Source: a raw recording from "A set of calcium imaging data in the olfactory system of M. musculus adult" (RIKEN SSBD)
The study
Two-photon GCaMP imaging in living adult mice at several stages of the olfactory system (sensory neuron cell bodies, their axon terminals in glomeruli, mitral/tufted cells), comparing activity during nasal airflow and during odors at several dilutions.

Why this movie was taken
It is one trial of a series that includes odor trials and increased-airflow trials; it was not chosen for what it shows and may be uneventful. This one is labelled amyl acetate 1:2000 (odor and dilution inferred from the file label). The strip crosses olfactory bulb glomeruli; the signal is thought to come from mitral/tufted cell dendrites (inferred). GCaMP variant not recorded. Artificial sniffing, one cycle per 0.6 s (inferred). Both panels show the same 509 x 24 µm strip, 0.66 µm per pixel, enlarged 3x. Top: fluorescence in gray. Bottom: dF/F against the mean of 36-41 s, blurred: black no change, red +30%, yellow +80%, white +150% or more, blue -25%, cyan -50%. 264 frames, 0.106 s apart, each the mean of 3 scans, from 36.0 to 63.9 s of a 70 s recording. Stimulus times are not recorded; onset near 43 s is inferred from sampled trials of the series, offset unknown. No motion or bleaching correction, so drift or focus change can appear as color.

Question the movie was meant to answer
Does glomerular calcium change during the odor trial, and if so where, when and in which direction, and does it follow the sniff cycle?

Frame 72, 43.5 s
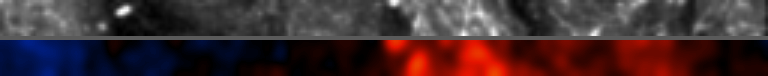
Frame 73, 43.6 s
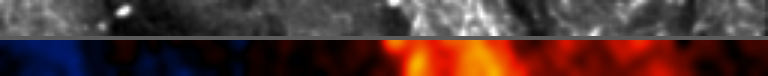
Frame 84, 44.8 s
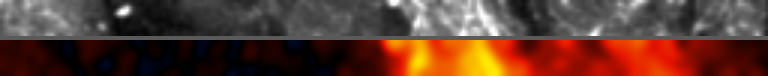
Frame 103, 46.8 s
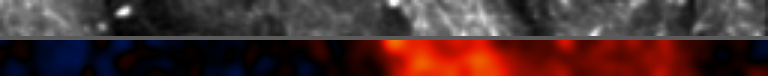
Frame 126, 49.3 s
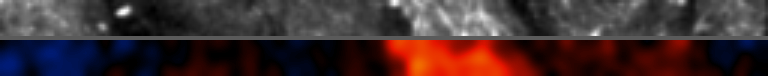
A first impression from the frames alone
Odor nearly abolishes one tuft's opposite-phase sniff rhythm while its mean calcium looks unresponsive. Notes: the last tuft beats in opposite phase to the first before odor, rises to about 19% at 44.1 s, returns to baseline by about 46.6 s, then stays almost flat until after the middle tuft collapses. Its beat falls from about 2.6% to 0.5% and is visible again by about 59 s, with clear beats at 63.2 and 63.7 s. The summary says the beat persists in an increased-airflow trial. A glomerulus scored as back at baseline therefore still differs in its timing signal. Inference: odor-recruited lateral or presynaptic inhibition, sensory adaptation, or desynchronised dendrites that average out. Recovery seems to lag the inferred offset by a few seconds, which would favour a slow process such as GABA-B inhibition or adaptation. Caution: the beat is small and this is one trial.

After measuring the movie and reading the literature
Odor nearly erases one glomerulus's sniff rhythm
In one odor trial, one of three clearly pulsing processing units in a mouse's smell centre almost stopped pulsing with each artificial sniff although its average brightness was back near normal; in the one trial of increased airflow it kept pulsing, but at a different moment of the sniff.

The tests that would settle this could not be run: repeats of the odor, blanks, other dilutions, and imaging of the incoming axons. What follows is one tuft in one odor trial, with one airflow trial for comparison.

Before odor, three tufts in this strip of mouse olfactory bulb pulse clearly with each artificial sniff. The last pulses in opposite phase to the first, in 2 of 2 trials. During odor 1 of 3 loses its pulse; during airflow 0 of 3 do.

The loss is seen clearly. Sniff-locked amplitude went from 4.4% to 0.9% and back to 3.3%. All 8 two-cycle windows during odor were below 2.3%, against 0 of 5 before. Restoring a quarter of the earlier beat in software doubled the measured value, so a modest surviving pulse would have shown. The other two tufts kept beating. Averaging did not create the loss, because it is present pixel by pixel, and constant display processing cannot switch it on and off. The tuft first rose about 31%, then came within 3% of baseline; it looks unresponsive only later.

Several results go against a specific odor effect. After odor, 3 of 7 windows were as low as those during it, and in airflow 2 of 8 were low. Other tufts also lose part of their beat after the stimulus: the neighbour in both trials and the first tuft after airflow. Recovery begins near the inferred offset and is gradual, so a delayed slow process is not specifically favoured.

The reader missed that airflow moves this tuft's beat by about 100 degrees. That raised the idea that odor adds a sniff-locked drive that cancels the beat. A stricter fit weakened it: the remainder mostly keeps its old phase and regrows there, and the apparent rotation at onset was not robust. A block-by-block test had no power. Reduced modulation is now the leading account, though silencing alone fits poorly because mean calcium was higher during the loss than after it. The mechanism is untested; inhibition and adaptation cannot be separated.

Loss of sniff locking by odor is known. The nearest paper I opened, PMC8059884, shows glutamate input to these dendrites losing inhalation coherence with concentration, substantially for esters, and coupling that depends on the odorant in one glomerulus. What remains is a new case: an antiphase air rhythm lost at near-baseline mean calcium. The probable source paper (listed) could not be opened, and the file name suggests its Figure 4 uses this trial.

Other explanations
1) Cancellation by added sniff-locked drive at the opposite phase, about 30%. For: airflow redirects the same tuft's beat (added vector 6.45% at 40°); in odor the change needed is 3.65% at 5°. Against: that vector follows by arithmetic from any loss; the remainder keeps its old phase; near-exact cancellation for about 9 s while other tufts' responses decline is a coincidence. A phase rotation at 44-46 s seen in a check was not robust with a stricter fit (174, 118, -4, -129, -139°; amplitudes near noise), so I no longer use it. A block-by-block test of gain against addition had no power (odor slope 0.13, 95% -0.08 to 0.39; but the earlier beat's own half-to-half slope was only 0.18). 2) Desynchronised dendrites, about 8%: against, pixel-wise amplitude (about 4 µm) fell 4.64 to 1.59, near off-band 1.21 mean, 1.48 maximum; finer mixing not excluded. 3) Artefact, about 5%: sniff-band x-shift of the right-hand region 0.09 px before, 0.06 during; airflow 0.10 and 0.10. The odor fall in shift goes the same way as the beat, but the calcium signal itself can bias registration, and phase is uniform over the tuft and changes at its border. 4) Spontaneous waxing and waning, about 7%: 3 of 7 later windows were as low as odor windows, and other tufts' beats also change: neighbour falls after stimulus to 2.13% (odor) and 3.82% (airflow), first to 4.26% (airflow). 5) Frequency doubling: 3.33 Hz fell 0.63 to 0.30, so no.

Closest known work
Nearest: PMC8059884 (opened, passages read). Glutamate onto mitral/tufted dendrites: coherence to 2-Hz inhalation falls with concentration (0.86, 0.75, 0.56), substantially for the tested esters; in awake mice one glomerulus may couple to respiration for one odorant and not another. Same: odor-dependent loss of sniff locking. Differs: glutamate, often with tonic increase. PMC3027679 (opened, passages read): rat units in which sniff-synchronised, suppressed-synchronised and non-synchronised patterns change with airflow; spikes, not calcium. PMC7378796 (opened, passages read): sniff-locked calcium and patch data, odor phase shifts in putative mitral cells. PMC6597857 (opened, passages read): phasic suppression linked to clean-air inhalation, a possible source of an antiphase beat. PMC3610170, PMC6367436: search results only. Left as new: the one-trial case of a pre-existing antiphase air rhythm lost at near-baseline mean calcium; I read passages, not whole papers.

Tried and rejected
Motion; bleed from neighbour (phase and amplitude do not fit); pixel-wise desynchronisation; second harmonic, no-gamma and colour-panel readings, saturation; repeated frames; subregions, injection, off-band null. Withdrawn after a check: the phase rotation at 44-46 s as support for cancellation, and the statement that no window outside odor is as low (3 of 7 later ones are). Gain-versus-addition block test: no power. PROCESSING: subtraction of a slow average was the same for all epochs and kept an injected beat; averaging over the tuft did not create the loss; 3-scan averaging at 0.106 s lowers a 0.6-s beat only slightly and equally throughout (inference); display smoothing and 8-bit range are constant, and saturation is negligible. The 36-63.9 s excerpt hides earlier and later variability, which limits the spontaneous-change test.

